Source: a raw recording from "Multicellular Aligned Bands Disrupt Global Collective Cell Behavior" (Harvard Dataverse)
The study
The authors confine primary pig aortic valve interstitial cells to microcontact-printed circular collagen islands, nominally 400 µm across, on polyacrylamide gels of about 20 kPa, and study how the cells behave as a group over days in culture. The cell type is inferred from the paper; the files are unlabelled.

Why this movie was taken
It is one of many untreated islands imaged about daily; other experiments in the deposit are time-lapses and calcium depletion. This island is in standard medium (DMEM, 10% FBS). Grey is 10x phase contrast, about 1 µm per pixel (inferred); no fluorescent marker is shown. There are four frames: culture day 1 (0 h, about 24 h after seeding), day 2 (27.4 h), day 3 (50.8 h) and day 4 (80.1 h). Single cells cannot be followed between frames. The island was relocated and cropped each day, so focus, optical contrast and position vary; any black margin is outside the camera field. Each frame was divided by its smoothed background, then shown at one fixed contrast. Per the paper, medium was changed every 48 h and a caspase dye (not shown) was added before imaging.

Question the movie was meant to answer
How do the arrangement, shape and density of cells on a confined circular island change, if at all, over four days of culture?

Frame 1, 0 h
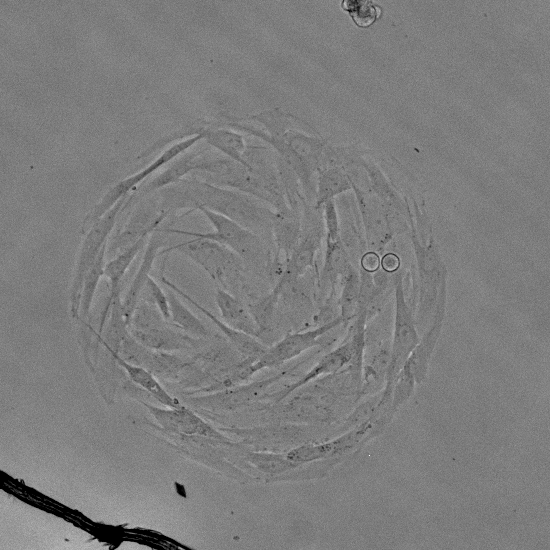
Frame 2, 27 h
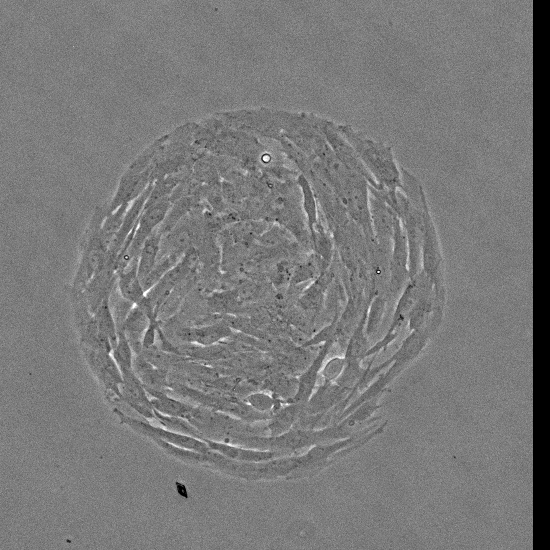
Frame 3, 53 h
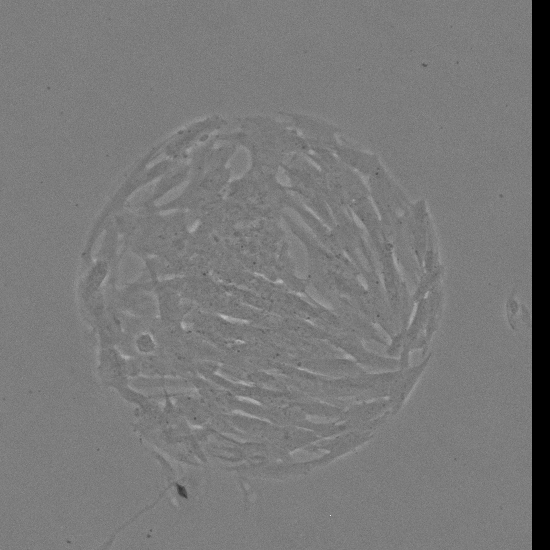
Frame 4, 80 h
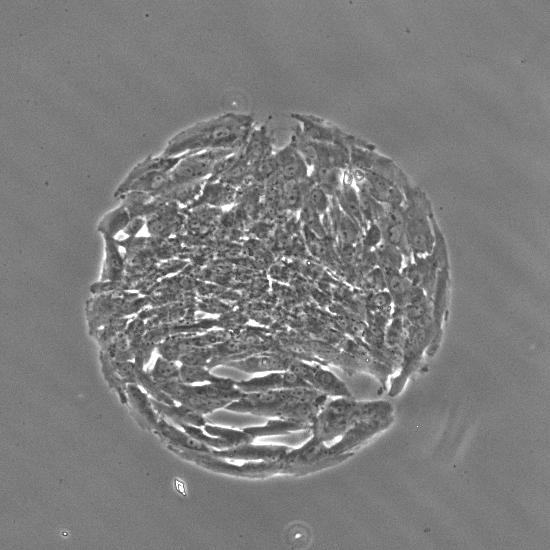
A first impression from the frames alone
The rim fails, recovers and fails again at nearly the same site, closer to the old notch than to the fan's focus. The frames show a small notch with a free cell tip at 27 h, a full-radius straight edge at 53 h and a deep cleft at 80 h. Judged by eye, the 27 h notch and the 80 h cleft mouth lie at almost the same angle around the disc. The 53 h fan converges some 15 degrees higher on the rim. The earlier notes attribute the cleft mainly to the fan. This offset suggests the site may also keep a local weakness, such as damaged or thin collagen, poor new matrix or a lasting weak contact, which cells can bridge but not hold under load. Chance recurrence is possible with only two events.

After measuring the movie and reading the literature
Island edge gaps twice in one sector
One sector of a round cell island's edge was indented on day 2, covered by cells on day 3 and split on day 4, but that split also lies where a fan of aligned cells meets the edge, so the images do not show a lasting weak spot.

The tests that would decide this, labelled collagen, traction or adhesion maps and imaging between days, cannot be run on these files. What follows is position only, from one island with four daily frames.

The first reader saw the lower-right edge break on day 2, recover on day 3 and break again on day 4, and suggested a lasting weakness because the breaks seemed closer to each other than to the point where a fan of aligned cells met the edge.

The sequence is largely real. After registration, which revealed a 2.5 degree rotation on the last day, the day-2 indentation spans 12 to 46 degrees below right-horizontal and is 26-28 px deep. On day 3 that rim is within about 4 px of the circle over 25-40 degrees, with a straight edge and a residual step near 45. On day 4 it is set back from 15 to 39 degrees, with a cleft mouth near 38. Whether cells detached or simply moved cannot be seen.

The offset on which the interpretation rests depends on the landmark. The day-3 fan converges near the rim at about 27 degrees. The day-4 set-back is centred at 27.1 and the old notch at 30.5. Using the cleft mouth and deepest notch point, the old notch wins, and the fan is 11 degrees away, not 15. Notch, fan and cleft share one sector, so this island cannot separate them. Of random rotations, 6.4% overlap as well.

Three other islands were opened. Over all four, 6 of 10 clefts or gaps lie within 15 degrees of a band end measured the day before, against 1.7 expected. The list was made by eye with the axis known. Four of 10 do not fit, three of them in this island, including its deepest gap, at the top, which followed a thin or stepped edge on day 3. Three of five clefts in the other islands had no evident earlier notch. One gap, in 21-1, was open, covered, open and mostly covered over four days, far from a band end. That shows gap recurrence elsewhere, and can be read as ordinary turnover or as a weak site.

The best reading, at about even odds, is edge gaps that open and close, with this split forming where a band of aligned cells ends. That tension causes it is inference. The record's title makes bands the subject of the study; the paper could not be opened, and its statement that band ends can detach aggregates is recalled, not read. In the nearest paper opened, a model, alignment defects open holes that may heal. A weak spot in collagen or adhesion remains possible, since a bridging cell need not adhere.

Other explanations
1. Lasting local weakness (thin collagen, poor new matrix, weak contact), about 18%. For: same 12-46 deg sector; close match of the 80 h upper lip to the 27 h outline; residual step at 44-50 deg at 53 h and a possible one on day 1; the 21-1 bottom gap also reopened at one site, away from a band end. Against: the sector was covered to within a few px on day 1 and at 53 h; the 21-1 site was mostly covered by day 4 with no deep cleft; overlap is not beyond chance (6.4% of rotations). A straight 53 h chord could be a cell bridging without adhering, so this is not excluded.

2. Notch and band end linked without a substrate fault, about 15%: the notch's corners anchored the fan, or the growing alignment drew the edge in on day 2. For: notch and fan are within about 4 deg by centroid. Against: three clefts elsewhere formed with no evident earlier notch. Daily frames cannot give the order.

3. Chance overlap of unrelated edge gaps, about 17%. For: at least four rim gaps at 80 h, 6.4% overlap test, and gaps elsewhere that open and close. Against: it leaves the fan coincidence unexplained.

Data handling: misregistration is excluded (2.5 deg corrected; marks agree to 0.6 px). Flattening and fixed contrast could hide a thin, faint edge on day 1 or at 53 h but could not create the 27 h notch or the 80 h pocket. The 80 h phase halo biases absolute radius, so deficits use each day's own circle. Four daily frames mean that 'recovery' could hide several events.

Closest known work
PMC13469578 (Pinto et al. 2026; opened, passages read), the nearest paper opened: a model in which +1/2 defects in cell alignment concentrate strain and open holes that can heal or persist. Same: alignment defects locate failure, and gaps may close. Differs: simulated epithelium, interior holes, no printed edge, no site memory. Left as new: only a description of a rim gap that recurs in one sector of a fibroblast-like island, n = 1.

PMC10334361 (Jebeli et al. 2023; not opened, not in the open collection): same cells, islands and images; band-end detachment is recalled, not read.

PMC7614076 (Sonam et al. 2023, MDCK on soft gels; could not be opened; known through PMC13469578): hole formation correlates with defect location. Differs: epithelial, interior.

PMC8767198 (not opened; abstract only): calculates defect positions for spindle cells in confined shapes; no rupture.

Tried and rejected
The first rim tracers were polluted at 80 h by the phase halo or by bright gaps inside the rim; an outermost-dark contour replaced them for that frame. The automated tracer on 12-2 and 21-1 gave many gaps the zooms did not confirm, so other islands were scored by eye; where it disagrees, this is stated. On day 1 the second speck was confused with the fibre and corrected by eye. Sister islands 27-1 and 21-2 were not available. Not run: a blind test of notch versus axis across islands, which four islands are too few to support. Cannot be run here: collagen, fibronectin, traction or adhesion mapping and short-interval imaging. Ten literature searches found no report of repeat failure at one rim site.

